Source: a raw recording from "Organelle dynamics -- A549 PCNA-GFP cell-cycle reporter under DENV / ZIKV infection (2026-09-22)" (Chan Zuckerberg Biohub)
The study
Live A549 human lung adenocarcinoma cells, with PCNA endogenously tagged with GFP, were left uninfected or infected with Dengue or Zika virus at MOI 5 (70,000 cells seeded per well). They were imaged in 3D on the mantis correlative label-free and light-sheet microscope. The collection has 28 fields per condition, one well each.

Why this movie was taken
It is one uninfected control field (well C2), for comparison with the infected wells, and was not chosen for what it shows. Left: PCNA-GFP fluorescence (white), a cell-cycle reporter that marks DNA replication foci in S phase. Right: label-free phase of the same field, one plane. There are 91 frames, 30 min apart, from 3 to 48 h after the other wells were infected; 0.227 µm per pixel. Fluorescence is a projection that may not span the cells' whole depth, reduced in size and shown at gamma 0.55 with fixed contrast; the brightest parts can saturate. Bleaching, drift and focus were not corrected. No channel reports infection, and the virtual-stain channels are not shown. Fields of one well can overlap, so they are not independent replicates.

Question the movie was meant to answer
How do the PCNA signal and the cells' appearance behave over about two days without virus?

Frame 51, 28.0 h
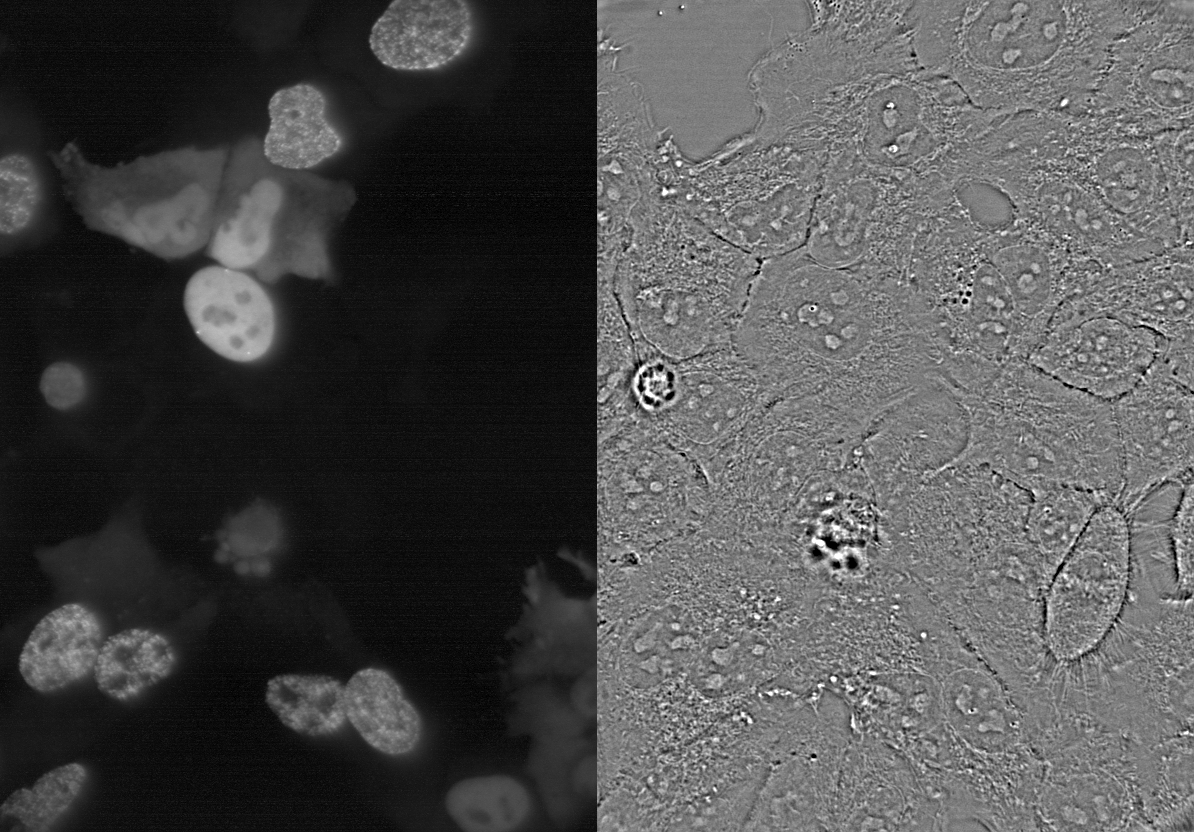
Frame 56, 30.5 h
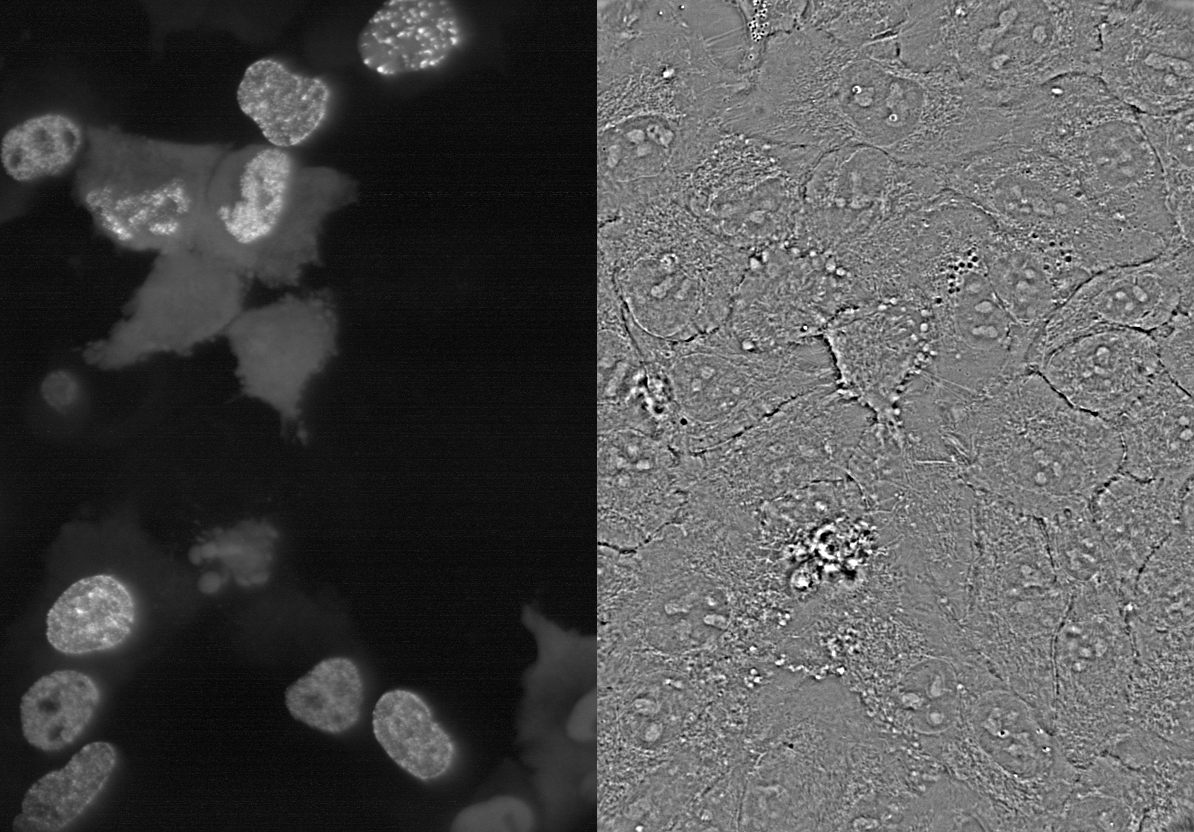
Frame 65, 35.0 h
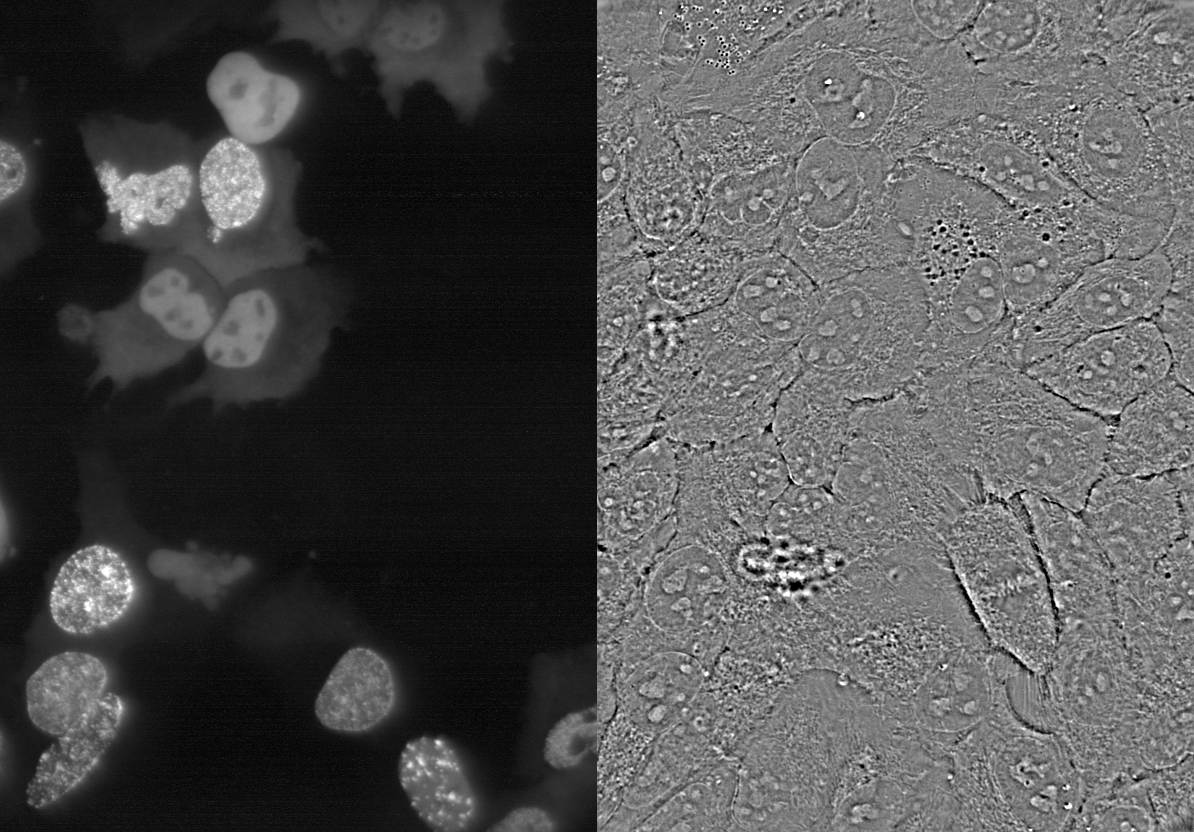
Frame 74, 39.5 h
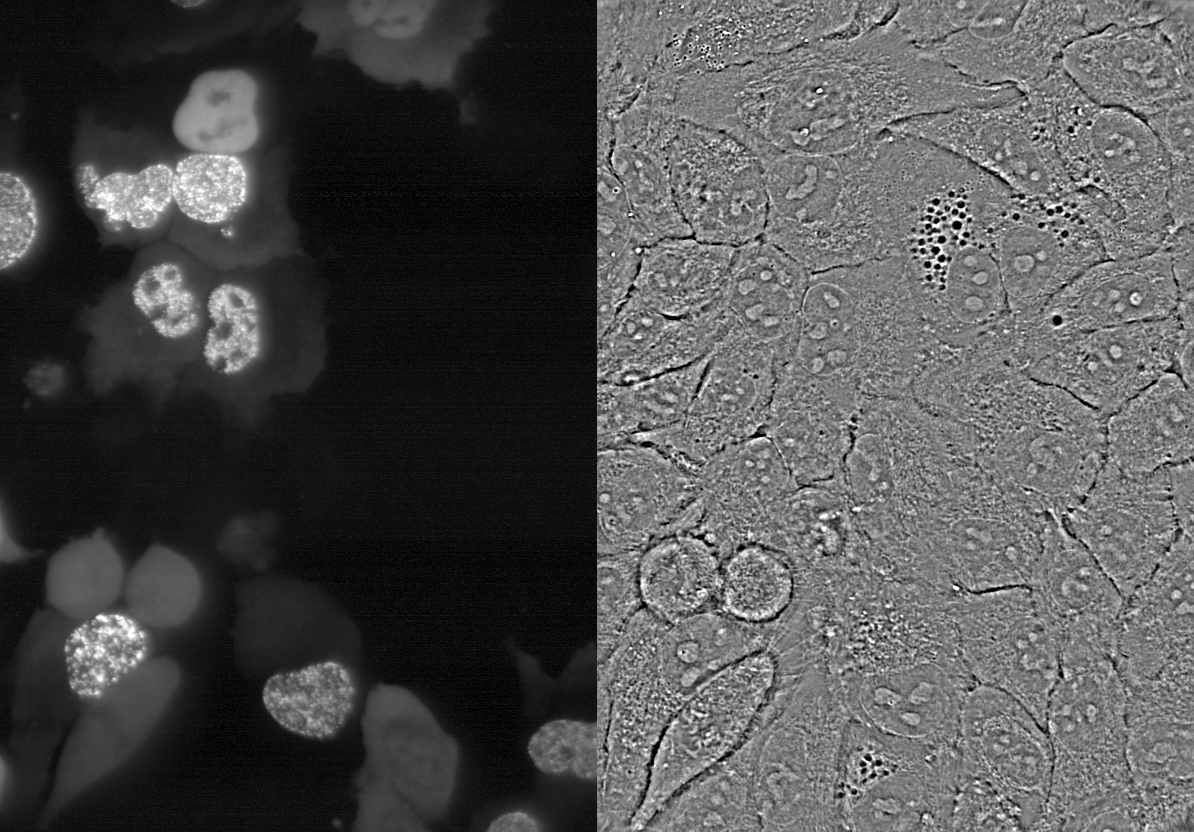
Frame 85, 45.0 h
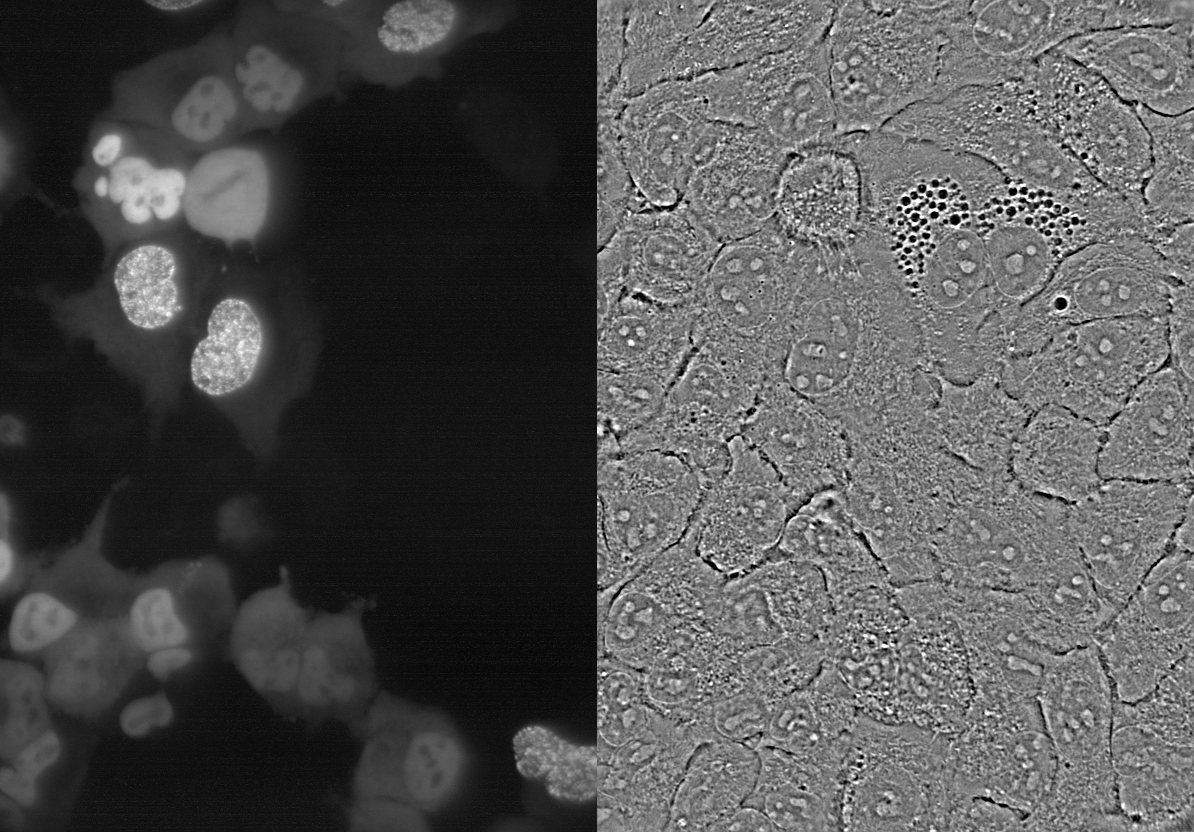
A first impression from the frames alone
Possible micronucleus formation by budding of an interphase nucleus during S phase. Frames: at 30.5 h the lobed nucleus is ragged. By 32.5-36 h one granular lobe protrudes at its outer end. At 37.5-40 h this lobe looks progressively separate, and at 41.5-42.5 h it is a distinct round body with its own foci, while the main nucleus has become more compact. At 44.0-44.5 h it is smooth, close in time to the main nucleus. Established: micronuclei usually arise from chromosomes or fragments missegregated in mitosis. Inference: this body may have pinched off, or been left behind as the main nucleus rounded, while DNA was replicating. Shared nucleoplasm until about 40 h would also explain why it replicated in step. A chain of bodies already separate since the 16.5 h division is the main alternative.

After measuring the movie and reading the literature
Nuclear lobe looks separate late in DNA copying
In one uninfected lung cancer cell, a lobe already visible on a misshapen nucleus before DNA copying began started copying with the rest and looked like a separate round body by the end, but these images cannot show whether it was ever joined or ever fully cut off.

This is one lobe in one cell, and the test it needs most, a resolved neck or envelope, cannot be run on projected PCNA images. Two brightness substitutes did not decide the matter.

An uninfected A549 cell divides at 16.0-16.5 h, and its left daughter has a multilobed nucleus. The first reader proposed that a lobe budded off in S phase. Rounded lobes are already visible in G1, by frames 44-54, so S phase did not create it. Foci appear in lobe and main nucleus within the same 30 min at frame 56. The lobe then narrows at its base and looks round from frame 78, at roughly 20-26 um2. Foci are gone from it by frame 83, and the cell divides at 87-88.

Did it separate? From frame 77 the dip between lobe and nucleus lies below every within-nucleus control in 7 of 9 frames, steadily so at 82-85. Frames 78 and 81 do not fit, and nuclei of two touching cells can look just as joined. Was it continuous before? Starting on time agrees with the one attached bud examined, in C2_0076, and differs from the one separate micronucleus, in C2_0003, which started about 2 h late. Delayed micronuclear replication is published (PMC8080619). But a partial seam is measured at frames 57-62, and a separate, import-competent body could keep time.

The sister nucleus adds a partial parallel. A small bud becomes resolvable just after its S onset at frame 53, is drawn out, and returns to the rim by 76. Its thread is visible by eye at about 66-70 but not measurable at 71-72. It is not seen to detach.

I put a G1 lobe narrowing during S at about 55% (full detachment about 25%, thin link about 30%), touching micronuclei since mitosis at about 33%, and projection or rotation alone at about 10%. Projection could contribute: the lobe/main brightness ratio jumps at frame 82. The cause of any narrowing is untested.

The nearest paper opened, PMC2851613, reports buds apparently becoming micronuclei in stressed HeLa cells at low frequency, and PMC3206950 links stalked buds to early S. What is left is a replication record of one such lobe in an untreated cell. None of four other control fields repeats it, and the record is silent. The raw 3D stack at frames 70-85, checked for a neck, is the cheapest decisive test.

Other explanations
(a) Touching micronuclei since telophase that move apart: about 33%. For: rounded outlines with seams in G1, seam of 0.76-0.85 at frames 57-62, second body losing foci early; touching nuclei of two cells can score as joined (0.97), so broad contact at 57-73 does not exclude it. Import-competent micronuclei could start on time, so synchrony does not refute it. Against: zero lag, unlike the one micronucleus in 0003. (b) De novo budding of this body in S: under 5%; the lobe is seen in G1. The sister's small bud does first become resolvable just after S onset (1 of 2 daughters), but it is not seen to detach. (c) Projection, rotation or focus change on an unchanged lobed nucleus: about 10%. For: the nucleus rotates, dip values fluctuate (0.54 to 0.95 over 77-81), the brightness ratio jumps at 82. Against: stable 0.55-0.56 at 82-85 and a rounded outline to frame 86. (d) Apoptotic fragmentation: excluded, the cell divides. (e) Infection: control well.

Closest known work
NEAREST, opened in passages: PMC2851613. HeLa H2B-GFP live imaging in hydroxyurea: buds form at mitosis exit or by protrusion of interphase nuclei (147/344, 43%), and some buds 'appeared to be converted to micronuclei' (Fig. 3F), at quite low frequency. Same: bud-to-micronucleus conversion in interphase, live. Differs: drug stress, HeLa, histone marker. Left as new: only a PCNA record of replication in such a lobe before apparent separation, in 1 untreated A549 cell.
PMC3206950 (passages): COLO 320DM, lamin-B1-negative buds on chromatin stalks, most frequent in early S, coupled to membrane blebs over minutes. Same: stalked S-phase buds. Differs: mechanism, time scale, double minutes.
PMC8080619 (passages): review; micronuclei show delayed replication, as in the 0003 case. Its reference by Okamoto 2012 (title only) reports replication in lamina-positive but not lamina-negative micronuclei.
PMC7502055 (passages): micronuclei mostly stable to mitosis.
Abstract or opening only: PMC11883270, PMC12669966, PMC3447815.

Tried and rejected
Saddle-brightness continuity test and best-line dip test: both undecided because positive and negative controls overlap. PCNA influx into the bodies at the end of S as proof of a shared nucleoplasm: rejected, areas grow with brightness and depth is not guaranteed. A check had misplaced seeds (e.g. frame 80) and was replaced by 13 and 25; in a check the main-nucleus ROI missed at frame 68 of 0003. My earlier statement that a dark gap persists at every frame 78-85 is withdrawn: 78 and 81 measure as joined. Search for a bridge or lagging chromosome at frames 27-36: inconclusive. Searches returned no live PCNA study of interphase detachment, which is not proof that none exists.

